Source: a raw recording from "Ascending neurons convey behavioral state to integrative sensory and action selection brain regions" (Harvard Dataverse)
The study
The authors screen ascending neurons, which project from the ventral nerve cord to the brain of adult Drosophila, imaging their axons in the neck connective by two-photon microscopy while the tethered fly behaves on a ball.

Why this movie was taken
It is the representative recording for one of 50 driver lines; different lines label different neurons and are not controls for each other. Adult female, SS30303 split-Gal4 driving OpGCaMP6f (cyan, calcium) and tdTomato (red, activity-independent); whitish where both are bright. Top: side camera, fly facing right, scale unknown. Bottom: axon cross-section, about 0.14 µm/pixel horizontally, vertical scale unknown. White outlines and magenta numbers (0, 1) are the authors' ROI marks and can hide part of an axon. Excerpt of 9.97 s (seconds 107-117 of a 150 s video) at 30 frames/s; the two-photon image updates only about 4.3 times/s. No CO2 puff is recorded. The video is compressed and shrunk, not dF/F; speckle is noise and can mask small changes, and black margins are probably padding or motion correction.

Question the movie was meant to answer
Does the calcium signal in the labelled axons change over time, and is any change related to what the fly is doing?

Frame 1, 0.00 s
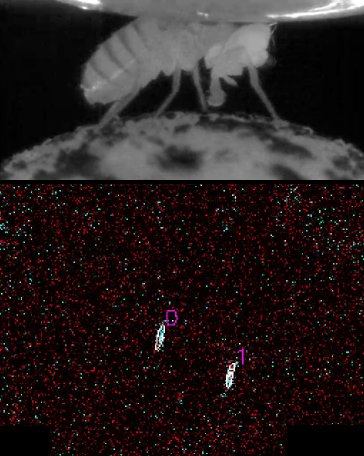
Ascending neurons carry information about the body to the brain: their cell bodies lie in the ventral nerve cord, where leg circuits operate, and their axons climb through the neck connective. This driver line labels two axon profiles here, probably a left-right pair. When such a neuron fires, calcium enters through voltage-gated channels and brightens OpGCaMP6f over a fraction of a second, fading more slowly. The tdTomato fill ignores activity, so a change in both signals together would point to axon movement or focus shift rather than firing. The experiment asks whether calcium in these axons follows a particular action, such as walking, grooming or proboscis extension.

The fly now stands with the visible legs planted on the ball and its proboscis extended, the labellum hanging just above the surface with the maxillary palps in front of its base. Proboscis motor neurons sit in the brain's gnathal region, so any proboscis-related signal in these axons would be reporting to the brain about an action the brain itself drives. Both axons contain some signal: OpGCaMP6f is detectable inside axon 0, while axon 1 looks whitish, with both fluorophores, although its outline hides much of it. One frame cannot say whether this is baseline or raised calcium, nor whether the legs are still.

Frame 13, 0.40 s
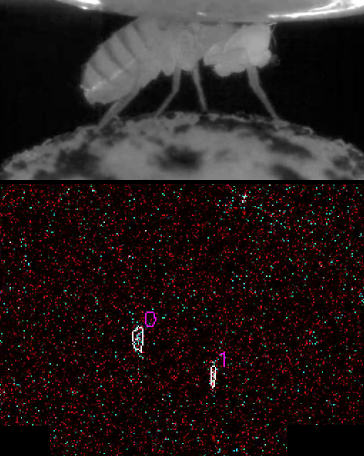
The fly ends a proboscis extension: over about 0.3 s the labellum lifts away from the ball and the mouthparts fold beneath the head. The visible legs stay planted and the ball does not turn, so this is a head-driven action without walking. Motor neurons in the gnathal region are probably driving the retractor and flexor muscles that fold the rostrum and haustellum.

Both axon profiles shift the same way in step with the retraction, by roughly 2.5-3 µm in all, so the neck tissue itself is moving. The likely cause is head and mouthpart muscles, or the oesophagus running through the neck, pulling on the connective.

Axon 1 loses most of its whitish signal by the end, and axon 0 looks sparser. Since tdTomato seems to fade along with OpGCaMP6f in axon 1, that axon sliding partly out of the imaged section explains its dimming at least as well as falling calcium, so retraction cannot yet be linked to a change in firing.

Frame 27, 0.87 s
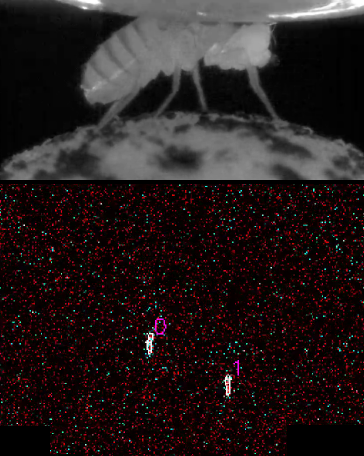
The fly finishes tucking its mouthparts away: the folded proboscis is drawn up tighter under the head, mostly by about 0.6 s, so the retraction was not quite complete at 0.40 s. Muscles folding the rostrum and haustellum probably drive this last step. The legs stay planted and the ball is still, so walking is not involved.

The neck connective keeps moving. Both axons shift back together by roughly 2 µm sideways, mostly in the last two-photon update, after the visible folding has nearly stopped. Tissue relaxing after retraction, or unseen movement of the pharynx or oesophagus, could explain this, and the slow imaging blurs the timing.

tdTomato becomes detectable inside axon 0 and later axon 1, alongside OpGCaMP6f in axon 0. Because tdTomato does not report activity, its return suggests that displacement contributed to the earlier dimming. Axon 1 ends with tdTomato but little clear OpGCaMP6f, which may mean low calcium, though its outline covers most of the profile.

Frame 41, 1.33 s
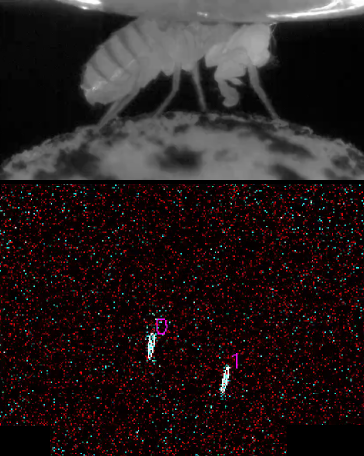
The fly extends its proboscis again, soon after tucking it away. The mouthparts are still folded at 0.93 s, emerge by about 1.03 s and are nearly fully out by 1.17-1.27 s, then hold there with the labellum hanging above the ball. Gnathal motor neurons are probably driving the rostrum protractor and haustellum extensors. The legs stay planted and the ball is still, so the fly is repeating extensions without walking.

OpGCaMP6f becomes visible in axon 1 as the proboscis emerges, and in axon 0 by the next two-photon update, while tdTomato inside the profiles becomes less evident. With the opposing signals, this is the first hint of a calcium rise, perhaps tied to extension. It remains tentative: both axons swing roughly 1.5 µm sideways and back, and their profiles tilt, so the connective is again being moved or deformed, and the outlines hide much of each axon. Repeats in later extensions would strengthen the link.

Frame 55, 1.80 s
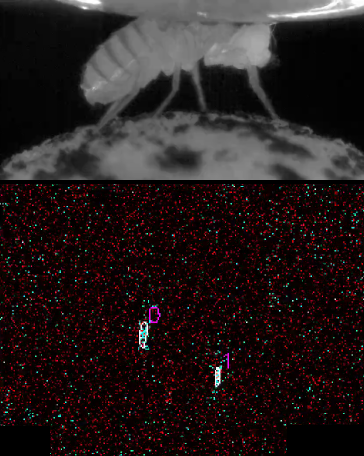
The fly ends its second extension: the labellum begins lifting at about 1.40 s, the haustellum and rostrum are well folded by 1.57 s, and the mouthparts lie tucked under the head by about 1.73 s. The legs stay planted and the ball is still. This retraction follows the first by about 1.3 s, which suggests gnathal motor circuits are alternating between protractors and retractors, though two retractions are too few to call it a rhythm.

The neck connective moves with this retraction too. Both axons shift together by about 1.5-2 µm sideways, lose their tilt, then partly return, so the coupling to mouthpart movement is repeatable.

OpGCaMP6f persists inside axon 0 after folding, whereas it became sparser after the first retraction. Axon 1 also keeps clear OpGCaMP6f beside some tdTomato once the proboscis is folded. Slow calcium decay could explain this, but so could a different position in the imaged section. Signal that outlasts the extension does not fit firing confined to it, so an extension-linked rise remains unconfirmed.

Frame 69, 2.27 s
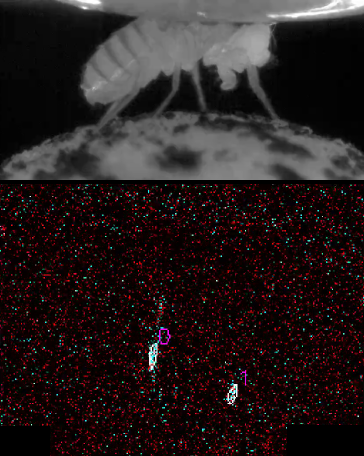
The fly begins another proboscis extension. The mouthparts are still folded at about 2.03 s, protrude by 2.20 s, and hang well below the head by 2.27 s. The last extension emerged about 1.2 s earlier, close to the retraction interval, which strengthens the case for a repeating cycle, probably generated in gnathal circuits. The legs stay planted and the ball is still.

The connective moves again. Axon 0 shifts sideways by about 1.3 µm and axon 1 by about 2 µm, so the tissue may deform as well as slide, and both profiles end tilted as in the previous extension. Much of this shift appears at 2.03 s, before the mouthparts visibly emerge. Internal head or pharyngeal muscles may contract first, or the tissue may still be recoiling from the last retraction; slow two-photon timing blurs the order.

OpGCaMP6f is already present in axon 0 before extension and stays there. Both fluorophores also appear in a faint streak beyond its outline, which fits movement through the imaged section. Axon 1 shows no clear rise, so this repeat does not yet support extension-linked firing.

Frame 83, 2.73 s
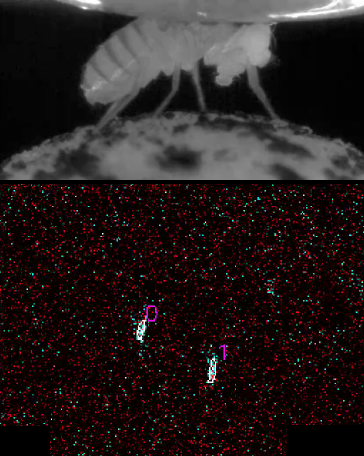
The fly completes its third extension and folds the proboscis again. The labellum is fully out by about 2.40 s, holds near the ball until about 2.57 s, then lifts, with the mouthparts mostly folded by 2.73 s. The last retraction began about 1.2 s earlier, so the cycle now looks regular, probably driven by gnathal circuits alternating protractors and retractors. The legs stay planted.

During the hold, OpGCaMP6f becomes conspicuous in axon 1 and stays strong in axon 0, with little matching gain in tdTomato. This repeat thus offers some support for an extension-linked calcium rise, one two-photon update after emergence. Axon 1 then loses part of this signal as folding proceeds, while axon 0 keeps its own.

Movement remains a rival explanation. The axons first draw about 1.4 µm closer together, so the connective may deform, then both swing sideways by roughly 3 µm with retraction, and OpGCaMP6f speckles spread outside the outlines.

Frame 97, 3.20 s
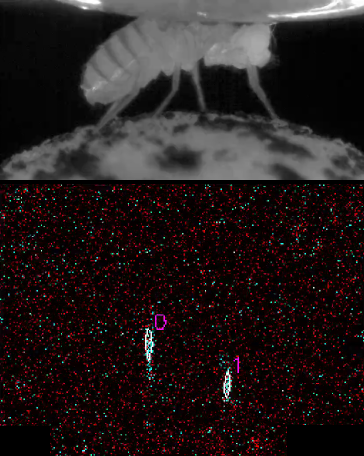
The fly finishes its third retraction: the labellum, still hanging below the head at 2.73 s, is pulled up by about 2.90 s and the mouthparts then stay tucked. The legs remain planted and the ball is still. This folded pause fits the earlier cycles, so gnathal circuits are probably between retractor and protractor bursts.

The connective again moves late. The axons shift sideways only slightly up to 3.13 s, then both swing about 1.5 µm at 3.20 s, roughly 0.3 s after folding ends, and axon 0 loses its tilt. A similar delay followed the first retraction, which favours slow tissue recoil or hidden pharyngeal or oesophageal movement over the folding muscles alone.

OpGCaMP6f remains in axon 0 and ends in a streak beyond its outline, while axon 1 keeps a weaker signal. Averaged over this third cycle, axon 0 is about a fifth brighter in OpGCaMP6f than during the first two seconds, with no gain in tdTomato. That suggests calcium carried over from one extension to the next, through indicator decay or sustained firing, although the streak shows that displacement adds noise to any single image.

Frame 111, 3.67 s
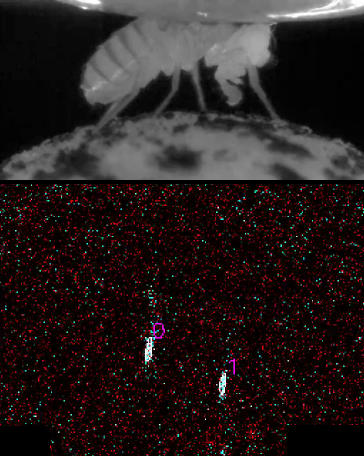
The fly extends its proboscis for the fourth time. The mouthparts start to emerge at about 3.37 s, are nearly out by 3.50 s and hang above the ball through 3.67 s. Extensions have now begun at roughly 1.03, 2.20 and 3.37 s, so the cycle is regular, and gnathal circuits probably drive it as a rhythm. The legs stay planted and the ball is still.

The connective moves with the extension: both axons swing about 1 µm sideways, tilt again, then swing back. Axon 1 travels farther on the return, leaving the pair about 1 µm closer, as during the third hold.

OpGCaMP6f becomes somewhat clearer inside axon 1 during emergence and early hold, with little tdTomato change there, which again weakly supports extension-linked calcium entry. Axon 0 also looks fuller at emergence, but its tdTomato rises with it. Faint signal beyond axon 0's outline switches from one end to the other and briefly includes tdTomato, so displacement or deformation still contributes.

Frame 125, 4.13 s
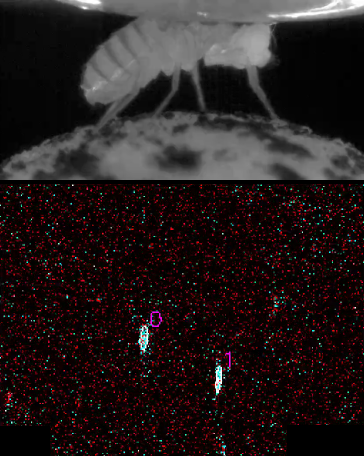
The fly ends its fourth extension. The labellum begins to lift at about 3.73 s, the mouthparts are mostly folded by 3.90 s, and they lie tucked under the head from about 4.0 s. This retraction follows the third by about 1.1 s, again with planted legs and a still ball, so the rhythm persists, probably with gnathal circuits switching from protractors to retractors.

The neck connective follows: both axons swing about 1.3 µm sideways during folding, then return by 0.5-1 µm once the mouthparts are tucked, and their tilt lessens.

OpGCaMP6f in axon 1 does not fall with this retraction. During folding it is mixed with more tdTomato, and once the proboscis is tucked it is as clear as at any earlier moment, with less tdTomato. Axon 0 likewise keeps clear OpGCaMP6f. Signal this strong in both axons while the mouthparts are folded weakens a simple extension-locked calcium rise and fits calcium sustained across the cycle, although shifting position still colours individual images.

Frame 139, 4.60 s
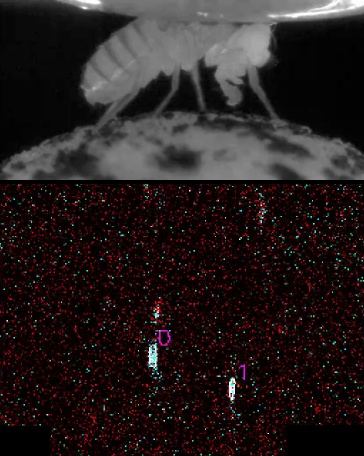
The fly starts its fifth extension. The mouthparts are still folded at 4.30 s, begin to protrude at 4.37 s and hang well below the head by 4.53-4.60 s, with the legs planted and the ball still. This onset follows the last by only about 1.0 s rather than 1.15 s, so the gnathal rhythm is probably regular but not fixed, with a shorter folded pause.

The connective moves as the mouthparts emerge: axon 0 shifts about 1 µm and axon 1 about 2 µm, so the pair spreads apart before closing slightly. The tissue may be stretched as well as carried.

OpGCaMP6f dims inside axon 1 at emergence while tdTomato remains detectable, then returns at 4.60 s along with stronger tdTomato, so neither change is a clean calcium signal. Axon 0 is brighter: over the last cycle its OpGCaMP6f runs about 25-30% above the first two seconds with tdTomato unchanged, which suggests calcium building up over successive extensions. Both fluorophores in a patch beyond its outline again implicate movement, and a rise locked to each extension remains unproven.

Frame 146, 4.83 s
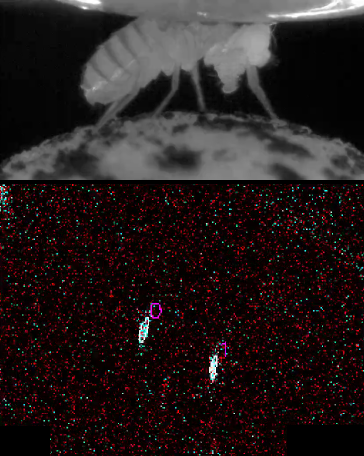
The fly ends its fifth extension: it holds the proboscis out until about 4.73 s, then folds it quickly, with the labellum well up toward the head by 4.83 s. The legs stay planted and the ball is still. This retraction follows the fourth by about 1.0 s, matching the shortened onset interval. Each recent extension has lasted about 0.4 s, so the folded pause seems to be what varies, perhaps because gnathal circuits time their protractor bursts more tightly than the gap between them.

The connective deforms again in the only new two-photon update: axon 0 shifts sideways about 1.3 µm and axon 1 about 2.5 µm, drawing the pair closer, and both profiles tilt. The patch beyond axon 0's outline disappears.

OpGCaMP6f becomes sparser in axon 0 but stays detectable in both axons. With this much displacement, defocus is as likely as falling calcium, and one update cannot separate the hold from the start of folding.

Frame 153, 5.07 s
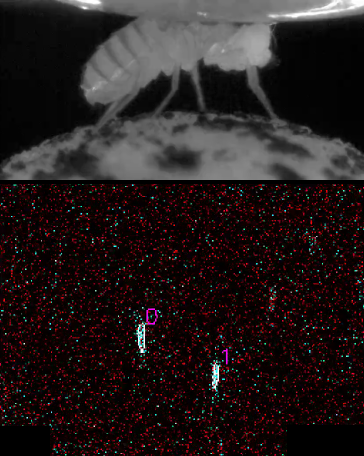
The fly completes its fifth retraction, probably as gnathal retractor and flexor motor neurons finish their burst. The labellum, still hanging below the head at 4.83 s, lifts mainly between 4.87 and 4.93 s, and the mouthparts are tucked away by about 5.0 s. The legs stay planted and the ball is still.

The connective moves again in the only new two-photon update. Both profiles move mostly along the tall axis of the section, probably dorsoventrally, and lose their tilt, while spreading apart sideways by only about 0.5 µm. A faint profile with both fluorophores appears on the far side of axon 1 from axon 0. It may be another labelled neurite entering the imaged section, which would fit tissue also sliding lengthwise through it.

OpGCaMP6f persists in axon 0 and looks clearer inside axon 1, where tdTomato flecks become less evident. A calcium rise is possible, but seeing it at folding does not fit simple extension-locked firing. Slow indicator kinetics, displacement and the outlines leave this unresolved.

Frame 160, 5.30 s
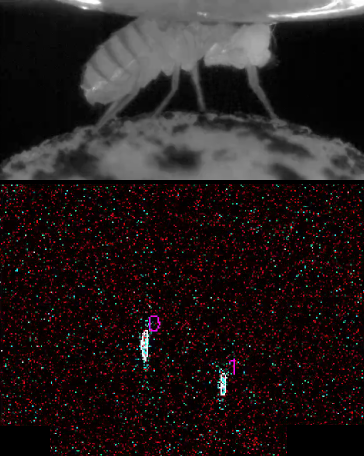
The fly rests between extensions, with its mouthparts folded under the head, legs planted and ball still. Gnathal circuits are probably between retractor and protractor bursts. The pause has lasted about 0.3 s since folding ended, within the range of earlier cycles.

The connective nonetheless moves in the one new two-photon update: axon 0 shifts about 0.6 µm sideways and axon 1 about 1 µm, spreading the pair, and both also move along the tall axis of the section, probably dorsoventrally. The same drift during the folded pause followed every earlier retraction, so slow tissue recoil or hidden pharyngeal or oesophageal movement looks increasingly likely. The faint profile on the far side of axon 1 disappears, which fits a neurite passing briefly through the imaged section.

OpGCaMP6f persists in axon 0, alongside tdTomato flecks, and remains visible in axon 1. Signal in both axons while the proboscis is folded argues against calcium being confined to extension, but slow decay and displacement still prevent a firm reading of firing.

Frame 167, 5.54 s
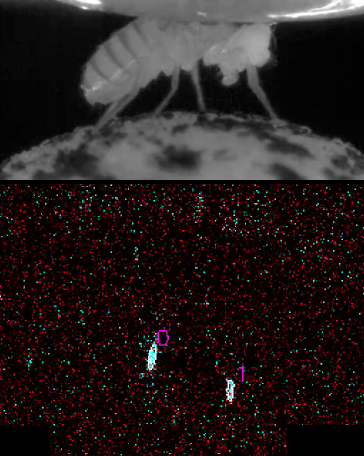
The fly begins its sixth extension, probably as gnathal circuits switch back to the protractors. The mouthparts are still folded at 5.40 s, protrude at 5.47 s and hang partway toward the ball by 5.54 s, with the legs planted and the ball still. This onset follows the last by about 1.1 s, within the earlier spread, so the shortened fifth cycle did not start a steady speeding up.

The connective moves in the only new two-photon update. Both axons shift sideways by about 1.1 µm, but axon 0 moves farther along the tall axis of the section and tilts again, as in earlier extensions. Faint patches rich in OpGCaMP6f also appear far from the axons, perhaps other tissue entering the section.

OpGCaMP6f fills axon 0 more fully than at any earlier moment while its tdTomato flecks become less evident, and it stays visible in axon 1. The opposing signals favour a real calcium rise in axon 0, riding on a level already well above that of the first two seconds. Displacement still makes this single update weak evidence for a response to emergence itself.

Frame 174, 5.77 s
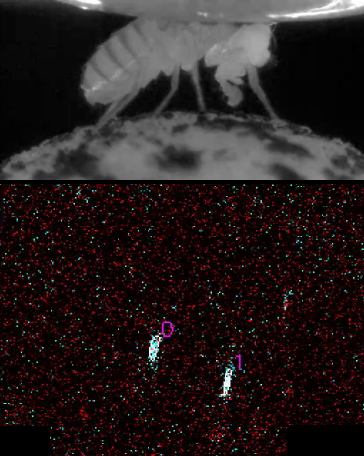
The fly completes its sixth extension, probably as gnathal protractor and extensor motor neurons finish unfolding the rostrum and haustellum. The labellum descends steadily from 5.54 s, is nearly fully out by 5.67 s, then holds above the ball through 5.77 s, with legs planted and ball still.

The connective deforms in the only new two-photon update. The axons move toward each other by about 1 µm, as in the third and fourth holds, and both move along the tall axis of the section while axon 1 tilts. Drawing together during the hold thus seems a repeatable mechanical effect of extension. A faint profile with both fluorophores appears on the far side of axon 1, perhaps the neurite glimpsed after the fifth extension.

OpGCaMP6f becomes patchier in axon 0, so its fuller signal at emergence does not build through the hold. Axon 1's profile lengthens, with OpGCaMP6f speckles beyond one end, but its interior is whitish and partly hidden by the outline. Displacement explains this at least as well as calcium entry.

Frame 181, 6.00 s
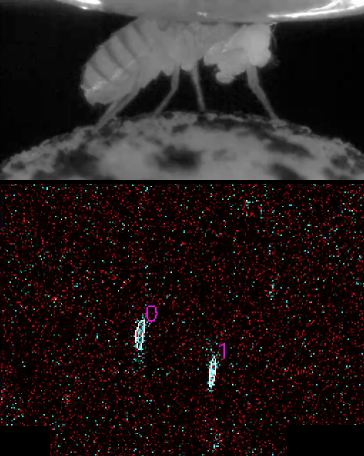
The fly ends its sixth extension, probably as gnathal circuits switch to retractor and flexor motor neurons. The labellum starts to lift at about 5.84 s, and the mouthparts are largely folded by 5.94 s but still hang slightly below the head at 6.00 s, with legs planted and ball still. The extension again lasted about 0.4 s, so its duration remains more constant than the cycle length.

The connective swings with the folding: in the only new two-photon update, both axons shift about 2 µm sideways together and their tilt lessens. The faint profile beyond axon 1 moves the same way by a similar amount, supporting the idea that it is a real neurite in the same tissue, although its tdTomato is now indistinct.

Axon 1 loses much of its whitish filling, leaving OpGCaMP6f with tdTomato flecks, and OpGCaMP6f becomes sparser inside axon 0 but streaks beyond its outline. Signal falling with folding recalls earlier retractions and could be calcium decay, but this displacement makes defocus at least as likely.

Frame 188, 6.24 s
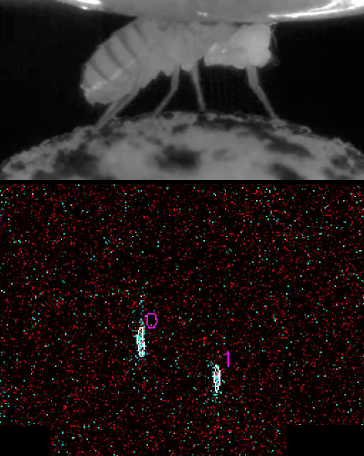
The fly finishes its sixth retraction, probably as gnathal retractor and flexor motor neurons end their burst. The mouthparts, hanging slightly below the head at 6.00 s, rise through 6.07 s and lie tucked from about 6.14 s, with legs planted and ball still.

The only new two-photon update closely repeats the end of the fifth retraction: both profiles move along the tall axis of the section, lose their tilt and spread by about 0.5 µm, here because axon 1 shifts sideways. The connective thus seems to take up a similar shape each time the proboscis is folded. The faint profile beyond axon 1 fades, as if leaving the imaged section.

OpGCaMP6f looks somewhat fuller in axon 0, with few tdTomato flecks, and its streak switches to the opposite end; axon 1 keeps both fluorophores in a shorter profile. Over the last cycle axon 0 has held OpGCaMP6f roughly 40% above its level in the first two seconds while tdTomato has not risen, folded phase included. That argues for calcium sustained across extensions rather than confined to each one, though displacement still blurs any single step.

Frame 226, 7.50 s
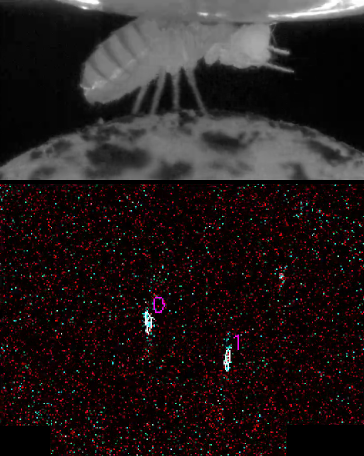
The fly breaks its stillness with a short bout of stepping during a seventh proboscis extension. The proboscis emerges just after 6.60 s, is out by about 6.8 s and folded by 7.30 s. From 6.8 s the middle and hind legs step, and a foreleg swings forward and is planted again at least twice by 7.13 s. The ball first rolls slightly toward the tail, then mostly toward the head in two surges; ball rotation toward the head corresponds to backward walking (PMC6197219). By 7.40 s both forelegs leave the ball, and by 7.50 s they are raised in front of the head on four supporting legs. Leg circuits in the ventral nerve cord thus move from stepping to what may be the start of anterior grooming, while the gnathal cycle completes one more extension.

The connective swings sideways with the extension as before, by up to 1.8 µm, but the profiles also drift along the tall axis of the section after 6.67 s, suggesting that posture adds to the displacement. A faint profile with tdTomato appears in a new place, probably other tissue entering the section.

Axon 0 holds its highest sustained OpGCaMP6f, about 45-50% above the first two seconds with tdTomato unchanged, and eases by 7.40 s. Neither axon rises further as the legs move, so this level seems to belong to the extension train rather than to stepping.

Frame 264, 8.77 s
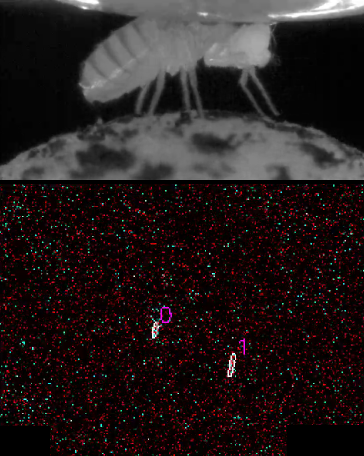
The fly moves its raised forelegs repeatedly against each other, then puts them back on the ball. Both are held at head height until about 7.57 s, then drop in front of the head and meet or cross near 7.63, 7.77 and 7.87 s, separating in between. This scissoring fits foreleg rubbing, which in other flies repeats at about 5-7 Hz alongside head sweeps (PMC8694699), although the camera barely resolves it. One foreleg is down by about 8.17 s, and both are planted from about 8.57 s. Leg circuits in the ventral nerve cord probably drive this brief grooming-like bout.

The proboscis stays folded throughout, so the gnathal rhythm has skipped at least one cycle. The axons now shift less than 1 µm sideways per update, below most earlier cycles and despite vigorous foreleg movement, which supports mouthpart or pharyngeal activity as the main cause of connective movement.

OpGCaMP6f falls in both axons: axon 0 drops back to about its starting level, and axon 1 falls well below its own by 8.57 s, while tdTomato stays strong in both. With the activity-independent marker maintained, falling calcium is the likelier reading. It begins as extensions stop and continues through the foreleg movements, so it does not look like a response to grooming.

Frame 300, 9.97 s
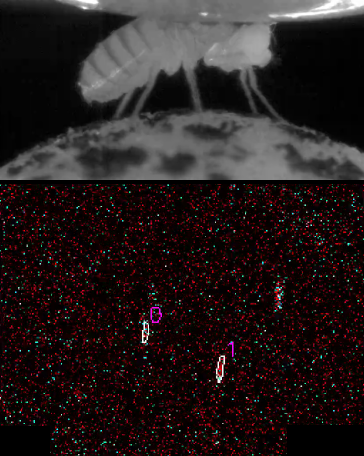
The fly makes an eighth, only partial proboscis extension and ends it with a second bout of stepping. The mouthparts protrude from about 9.07 s, some 2.4 s after the last onset, stay well short of full extension and are folded by about 9.47 s, so the gnathal rhythm paused and then weakly resumed. From 9.37 s the forelegs swing forward in turn, once both together, and the other legs step too. The ball rolls toward the tail until 9.50 s, then farther toward the head by 9.77 s, so leg circuits drive several quick steps and a new stance, with no visible rubbing.

The axons draw together by about 1.2 µm during protrusion, then swing about 2.3 µm sideways and separate as it folds, repeating the earlier mechanical pattern.

OpGCaMP6f brightens only slightly in axon 0 around this extension, with tdTomato beside it, and remains far below the level of the extension train. By 9.97 s it is sparse in axon 0 and weak in axon 1, while tdTomato persists in both. Neither the partial extension nor the stepping restores the earlier signal, so one brief extension or a few steps are not enough here. A separate profile carrying both fluorophores beyond axon 1 shows that tissue still moves through the section.

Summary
Ascending neurons carry signals from the ventral nerve cord to the brain, and calcium entering their axons during firing should brighten OpGCaMP6f but not tdTomato. The fly stood on a still ball and repeatedly extended its proboscis, probably under gnathal motor control. One extension was in progress at 0.00 s; others began near 1.03, 2.20, 3.37, 4.37, 5.47 and 6.6 s. The neck connective shifted, tilted and seemingly deformed with this cycle, carrying both axons by 1-3 µm. During the seventh extension leg circuits broke the stillness: the fly stepped from 6.8 to 7.4 s, rolling the ball mainly toward the head, as in backward walking, then raised both forelegs and scissored them together as in rubbing until about 7.9 s, with both planted again from about 8.57 s. A partial eighth extension began near 9.07 s and led into another bout of stepping. OpGCaMP6f in axon 0 climbed over successive extensions to about 50% above its starting level, held there until about 7.2 s, then fell in both axons to or below the start by the end, while tdTomato inside the axons hardly changed.

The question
The movie gives a clear answer to the first part. OpGCaMP6f changes slowly: in axon 0 it is low in the first two seconds, high from about 4 to 7 s and low again after 8.5 s. Axon 1 rises less certainly but falls clearly. Flat tdTomato makes a calcium change the likeliest cause. The change follows the train of proboscis extensions, but not each extension: signal persists in the folded phases, and extended and folded phases do not differ consistently. Stepping brought no further rise, and the signal fell through the foreleg rubbing; the late steps and single partial extension did not restore it. Cause remains open, because this is one train in one fly, the train's end overlaps with leg movements, and outlines, displacement and 4.3 Hz imaging hide fast events.

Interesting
1. Calcium accumulated over several extensions and outlasted each one. These neurons may tell the brain how long, or how often, the fly has been extending its proboscis, rather than report each movement. The slow rise and fall are convincing in axon 0, the meaning tentative, since slow indicator decay could sum brief responses. Comparing single extensions with trains of different lengths, using motion-corrected ratios and a calcium-insensitive GFP control, would test it.

2. The extension rhythm kept bouts near 0.4 s while cycles varied from about 1.0 to 1.2 s, then skipped at least one cycle as the forelegs moved. Separate circuits may time bouts and pauses, and foreleg actions may compete with extension, although the seventh extension overlapped with stepping. The rhythm is clear, the competition tentative. Scoring many bouts and activating foreleg circuits optogenetically would test it.

3. After each retraction in the main train the axons drifted back sideways through the folded pause, before the mouthparts emerged again. Tissue recoil, or hidden pharyngeal or oesophageal movement, could cause this. The coupling is convincing, the cause uncertain. Fast volumetric imaging of tdTomato and oesophagus, with pharyngeal muscles silenced, would help.

